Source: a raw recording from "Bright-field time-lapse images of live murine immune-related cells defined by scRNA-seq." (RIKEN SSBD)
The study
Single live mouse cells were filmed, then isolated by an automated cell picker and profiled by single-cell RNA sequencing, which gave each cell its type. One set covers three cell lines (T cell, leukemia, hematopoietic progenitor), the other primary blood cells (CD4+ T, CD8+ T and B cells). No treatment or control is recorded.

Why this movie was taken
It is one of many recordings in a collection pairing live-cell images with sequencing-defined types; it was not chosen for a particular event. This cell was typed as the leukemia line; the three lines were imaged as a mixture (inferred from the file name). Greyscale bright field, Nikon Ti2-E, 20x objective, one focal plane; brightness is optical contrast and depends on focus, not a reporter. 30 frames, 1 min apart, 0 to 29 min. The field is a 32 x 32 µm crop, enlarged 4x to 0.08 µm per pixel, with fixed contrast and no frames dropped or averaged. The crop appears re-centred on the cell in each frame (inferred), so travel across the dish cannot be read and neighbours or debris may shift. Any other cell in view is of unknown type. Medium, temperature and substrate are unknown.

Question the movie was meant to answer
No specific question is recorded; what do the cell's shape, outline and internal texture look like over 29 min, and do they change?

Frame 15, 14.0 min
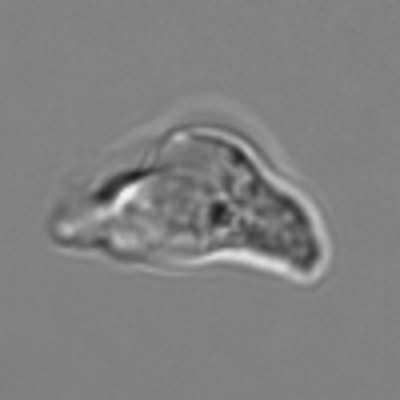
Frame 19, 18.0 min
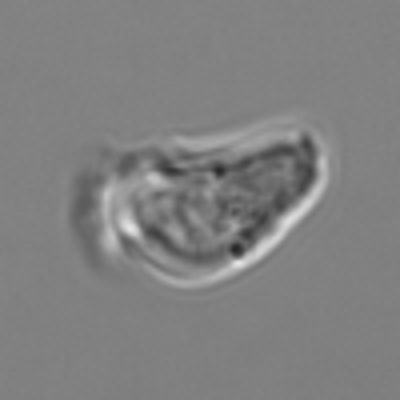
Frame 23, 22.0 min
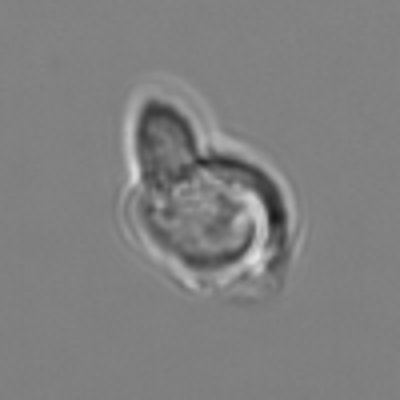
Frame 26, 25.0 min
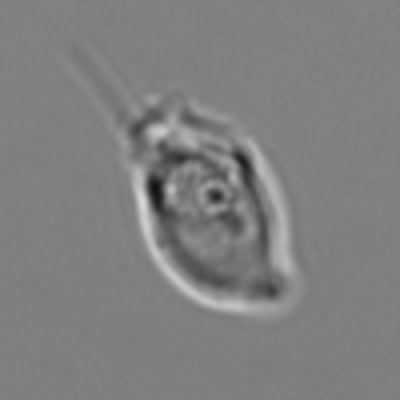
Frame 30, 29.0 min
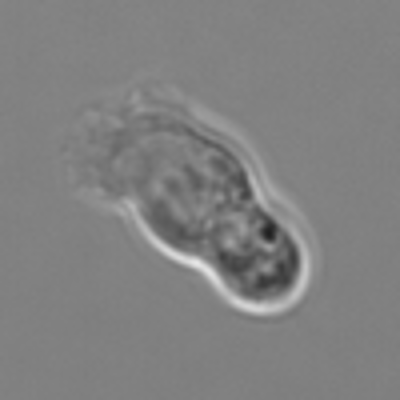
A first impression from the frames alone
Spontaneous polarity reversal: the tail collapses, rival protrusions coexist, and the old rear becomes the front. Frames: the tail narrows to a thin process (24-25 min). At 26 min three protrusions coexist: a dark spindle and a pale lobe at the old rear, and a blunt finger at the old front. By 27 min the old-rear lobe dominates and the other end is a smooth round body. At 29 min a broad ruffled front lies on the old-rear side and a granule-packed rear opposite. No stimulus is recorded. Knowledge: a myosin-rich rear normally resists becoming a front. Inference: loss of the contractile rear opened that end to protrusion, and the two fronts competed briefly before one won. The order (tail loss, then new front, then loss of the old front) is the informative part.

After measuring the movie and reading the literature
One leukemia cell reverses, tail becoming front
In one of four filmed mouse leukemia cells, a crawling cell put out a new front at its tail end while its old front was still extended, and within about three minutes was travelling straight back the way it had come.

First, what fails. The first reader's order was tail loss, new front, loss of old front. The first step cannot be sequenced: the knob tail is clear at 22-23 min, a cone at 24, gone at 25, and ragged structure is already at that end at 25. Myosin was not imaged, so loss of a contractile rear is conjecture. The event is one reversal in four leukemia cells, and one of two large direction changes in this cell.

What holds is the reversal. The crop follows the cell and hides travel, but the faint background outside it registers between frames. Loops that could be tested close within 0.32 um, and debris moves as predicted. The 27-28 min step is weak (z 17.8; chance up to 16.5), and is supported by two longer pairs; two others, with little shared background, gave contradictory near-zero shifts. The following step is clear by itself.

In the dish frame the cell climbs, curves left and turns with its tail kept. It then runs down-right, mostly at 4.5-6 um/min. At 24-25 min a thin double line trails from the rear. Its visible end is stationary within about 0.4 um, so it is better read as a retraction fibre left behind than as the tail narrowing; that identity is inference.

At 26 min a spindle and a pale lobe stand at the old rear while the old front is 2 um further on than a minute before. By 27 min the old front has withdrawn 5.4 um and the rear lobe has advanced 6 um. By 29 min the old front is 24 um behind its maximum, a ruffled sheet leads up-left and a granule-packed knob trails. Travel has turned by 174-179 degrees. New front before loss of old front is thus seen at 1-min resolution; simultaneous advance of both is not proved.

Rotation fits poorly because the sampled axis stays at 31-49 degrees, though an unsampled fast turn is not excluded. Recoil fits poorly because the front passes well beyond the fibre. The outlined area rises about 30% at 27 min, partly halo, so a brief second object is unlikely but not impossible.

Nearest known: stimulated HL60 reversals pass through the same tug-of-war (PMC8595366), and slower cells return unstimulated over their own footprint (PMC8257581). The new lobe lies near the fibre line, but earlier tail tips lie 1.6-2.8 um off it and simple backing-up predicts the alignment. This is a single clear example of known behaviour. The useful gain is that dish tracks can be recovered, so reversals could be counted across the collection.

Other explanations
1. Whole-cell rotation or fast U-turn (about 6%). For: the same cell turns with its tail kept earlier, and the neck-and-lobe shape at 27 min resembles its former tail knob. Against: sampled long axis stays at 31-49 deg through 25-29 min, and the ends trade advance and retreat along one line. Granule tracking, which could have tested rotation, failed.
2. Elastic recoil on the fibre, or flow (about 5%). For: a fibre was attached; the round progenitor in plate8_44 travels almost straight, 176 of 200 um, possibly drift. Against: the new leading end reaches -17.2 um, past the fibre's visible end (about -1) and the 20-22 min tail position (about -10), with a ruffled sheet ahead.
3. A second cell touching, or focus (about 4%). For: outlined area rises from 199 to 261 um2 at 27 min and returns to 208 (the outline includes the halo), and the 26-29 min lobes are partly out of focus. Against: one body at 25 and 29 min, joined by a neck, no incoming cell in the crop.
4. Crop or processing artefact (about 2%). Re-centring hides travel but registration restores it; enlargement and fixed contrast cannot create end-swapping. One weak registration step is noted above.

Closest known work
Nearest, PMC8595366 (opened, passages read): optogenetic reversal of HL60 neutrophil-like cells in channels. Same: multi-step reversal, old rear gains front character before the old front declines, cell lengthens in a tug-of-war; rear myosin II resists reversal. Differs: stimulated, 1D, with reporters. Left as new: only a single unstimulated, unconfined example in a mouse leukemia line, with a trailing fibre near the new front.
PMC8257581 (opened, passages read): unstimulated reversals of cells returning over their own deposited footprint, 1D and 2D. Differs: much slower (about 100 um/h), repeated bouncing.
PMC2808253 (opened, passages read): microtubules and RhoA/ROCK in T-cell tail stability and persistence; related mechanism, no such reversal in the passages read.
PMC7153896 (abstract only): depolarization and spontaneous repolarization at microlane ends. PMC10553818 (abstract only): Rac feedback and reorientation in HL-60 cells.

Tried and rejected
Darkest-granule tracking to test rotation: picked different structures in different frames, no result. First dim-spot check in plate2_34 disagreed by a median 8.9 px because the search box took in the cell; redone with the cell masked, agreed. Direct 27-29 and 26-29 min registrations gave near-zero shifts (z 14.6, 17.0) that contradict the chain; set aside for too little overlap, not refuted. High-gain view saturated. plate11_57 turn angles not used (52 px loop error). Claim that the fibre lies exactly on the old tail path: withdrawn. Claim of a large swing about a fixed tail tip: narrowed; the tip is fixed within about 0.4 um only at 20-22 min, when the axis turns about 20 deg. Searches for fibre-guided reversal found none; a check led to PMC8257581. Search covers titles and abstracts only.

